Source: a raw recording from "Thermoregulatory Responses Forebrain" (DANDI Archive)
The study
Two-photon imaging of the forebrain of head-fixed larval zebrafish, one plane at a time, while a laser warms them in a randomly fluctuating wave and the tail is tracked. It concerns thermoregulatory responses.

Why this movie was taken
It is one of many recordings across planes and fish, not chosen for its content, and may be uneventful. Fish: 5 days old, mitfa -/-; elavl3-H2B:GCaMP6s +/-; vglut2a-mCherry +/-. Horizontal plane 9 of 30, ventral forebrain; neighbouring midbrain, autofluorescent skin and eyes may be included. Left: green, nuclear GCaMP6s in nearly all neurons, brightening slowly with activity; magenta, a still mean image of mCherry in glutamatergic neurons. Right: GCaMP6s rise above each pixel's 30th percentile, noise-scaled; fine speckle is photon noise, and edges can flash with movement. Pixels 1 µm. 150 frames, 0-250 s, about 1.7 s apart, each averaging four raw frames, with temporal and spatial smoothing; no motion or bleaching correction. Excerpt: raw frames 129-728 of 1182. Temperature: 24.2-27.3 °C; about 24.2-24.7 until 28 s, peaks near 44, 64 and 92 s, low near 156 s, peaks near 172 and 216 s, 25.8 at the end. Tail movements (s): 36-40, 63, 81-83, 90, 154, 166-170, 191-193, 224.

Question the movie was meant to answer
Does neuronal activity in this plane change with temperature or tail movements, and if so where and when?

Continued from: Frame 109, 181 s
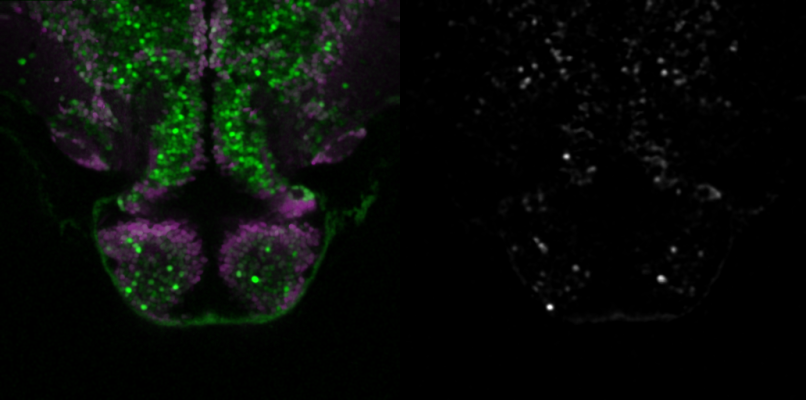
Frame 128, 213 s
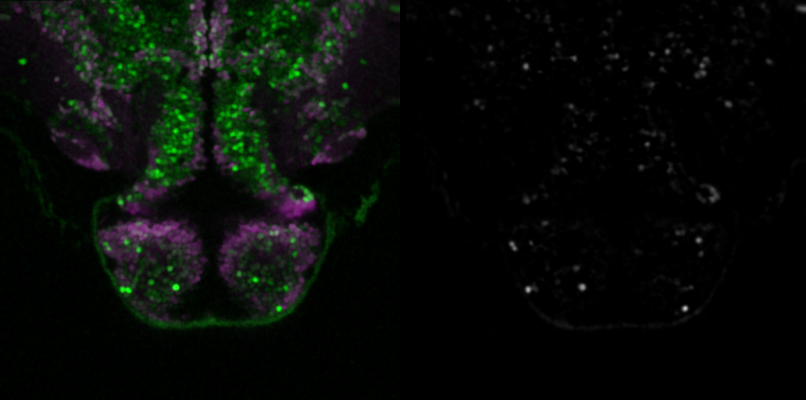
Neurons in both diencephalic columns activate again with the 191-193 s bout. They have settled to baseline by 186-190 s, although the fish was already rewarming from 184 s, and rise only once the bout starts, reaching about 20% above baseline at 194-195 s. By 198 s distinct nuclei still stand out in both columns and around the midline behind them, and they subside by 203 s. Warming before the bout left the columns quiet, so movement helps trigger this fifth rise. The skin outline brightens and raw nuclei sharpen toward 198 s, so refocusing probably adds to the later contrast.

The columns then stay weak with the tail still until 213 s. The fish is warm, near 27 °C, so warmth alone does not drive the broad response. The temperature is almost flat, however, so this does not test warming rate. The rings, probably habenulae, stay bright through it, while the medial-edge neurons are dim, as expected when the fish is not cooling. The clusters behind the columns rise again to about 201 s, then sink although it stays warm, so their warmth signal probably adapts.

The front lobes keep much of their own schedule. The front-margin neuron dims by 186 s, while a lateral ring-side neuron flares at 208 s and fades by 213 s. A long-active neuron in that lobe drops out at 213 s, perhaps displaced.

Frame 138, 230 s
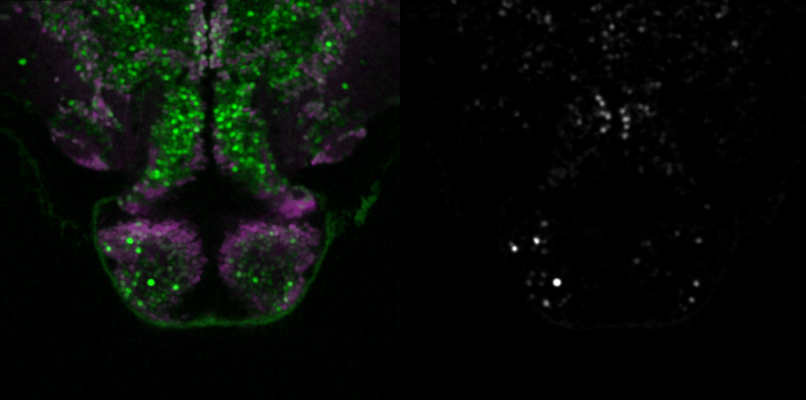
Neurons along the medial edges of both diencephalic columns activate together as the fish cools from its 216 s peak. They begin to rise by about 221 s, before the 224 s bout, and climb from well below baseline to about 45% above it by 230 s, as the temperature falls from 27.2 to 26.0 °C. The ring, probably habenula, dims over the same seconds. This repeats the pattern of the earlier cooling phases. Nuclei in the outer columns keep nearly the same arrangement while the medial ones brighten, so falling temperature explains the rows better than a plane shift.

The 224 s bout itself gives only a small, brief rise through the backs of both columns and around the midline behind them at 225 s. Like the 154 s bout, it happens as the fish is cooling or cold, and neither produces the broad surge that follows bouts during warming. Warming may therefore gate the columns' response to movement. The columns also stay weak at the 216 s peak with the tail still, so warmth alone is not enough.

In the front lobe opposite the ring, one neuron flares by 225 s and two posterior-lateral ones strengthen by 230 s. The flaring neuron and the more medial of the two were also the ones active in the falls after 100 and 136 s, while ring-side neurons wane.

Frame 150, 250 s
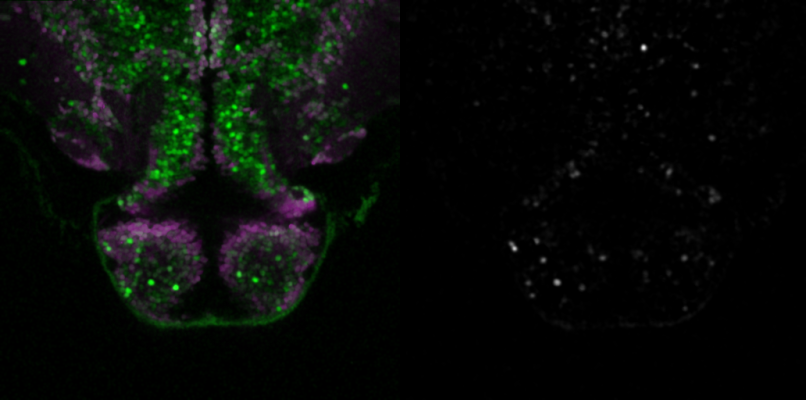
Without any tail movement, the medial-edge neurons of both diencephalic columns hold their shared rise from 230 to about 242 s, while the temperature falls to 25.4 °C and bottoms at 240 s. They weaken from 243 s and are nearly gone by 250 s as the fish rewarms to 25.8 °C. The rings, probably habenulae, return at 245-250 s, again without a bout. This pairing has followed each clear turn in temperature, and outer column nuclei keep their arrangement, so opposite responses to cooling and warming are likelier than plane drift.

Individual neurons join in. The one lateral to the ring-side column and the one behind the columns, both active in earlier cool phases, rise again; the lateral cell peaks at 243 s and then fades, while the other brightens from 237 s and stays strong through 250 s. In the front lobes, a ring-side marginal cluster flares at 237 s, and the bright neuron opposite, also a repeat from earlier cooling, holds until 243 s and then dims.

Overall, bouts during warming are the best correlate of broad column activity, while the medial-edge neurons follow cooling, the rings fade in cooling and return with warming, and clusters behind the columns follow warmth with a lag. One fish and one plane leave these as strong candidates rather than proof.

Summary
An ectothermic larva regulates its temperature largely by swimming, so its brain must link warmth to movement. Here nuclear GCaMP6s reports that firing only slowly. Neurons in the paired, probably thalamic columns, mostly poor in vglut2a-mCherry, rose together repeatedly: by about 70% at 40 s, weakly at 62-67 s, by a third at 84-86 s, by about 70% at 171-173 s, and by 20% at 194-195 s. Each rise decayed over several seconds, as expected of slow nuclear calcium.

Other neurons followed temperature. Medial-edge column neurons rose on both sides in nearly every cooling phase, including 22-28, 52-58, 93-120, 137-141, 151-154 and 221-242 s, with no bout needed. The paired mCherry-rich rings, probably the lower tips of the habenulae, did the reverse. Clusters behind both columns peaked a few seconds after most heat peaks. In the front lobes, probably telencephalon, many single neurons took turns, but some repeatedly joined the cooling or warming groups, and the lobes shared the two largest surges weakly. Small tissue displacements recurred, most clearly at 94-96 s and 166-171 s, and mimic some changes.

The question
Yes, with both. Broad activity in the columns changes with tail bouts that occur while the fish warms (36-40, 63, 81-83, 166-170, 191-193 s). Bouts at 81-83 and 191-193 s came during slow warming, and before the second the columns stayed quiet until the bout, so movement contributes. The two largest surges coincided with the fastest warming, about 0.2 °C per second, and the first began at 33-35 s, before movement. Bouts at 154 s, near the temperature low, and at 224 s, during cooling, gave little. Steady warmth near 27 °C with a still tail (203-216 s) did not drive the columns. Temperature itself is followed by the medial-edge neurons (falling), the rings (bright in warming, dim in cooling) and the posterior clusters (warm level with a lag, apparently adapting). This is one fish and one plane without motion correction, so these are correlations.

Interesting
1. Medial-edge column neurons brighten as temperature falls and fade when it turns upward, although they were quiet in the colder first 20 s. They may signal cooling rather than cold. Plane drift is a rival, but neighbouring nuclei kept their arrangement. Confidence is fairly high. Cooling steps with a stable nuclear marker and fast volumetric imaging would test it.

2. Clusters behind both columns peaked at about 45, 71, 94 and 176 s, soon after the heat peaks, and were much weaker at 216 s despite similar warmth. They may carry a delayed, adapting warmth signal. Confidence is moderate. Repeated heat pulses, sorted into trials with and without bouts, would separate heat from swimming and measure adaptation.

3. The columns answered bouts during warming but barely answered those at 154 and 224 s. Warming could gate a movement signal, or bouts of different strength could be compared by chance. Confidence is low to moderate, with eight bouts. Evoking bouts by another stimulus during imposed warming and cooling, with an inhibitory-neuron marker, would test it.

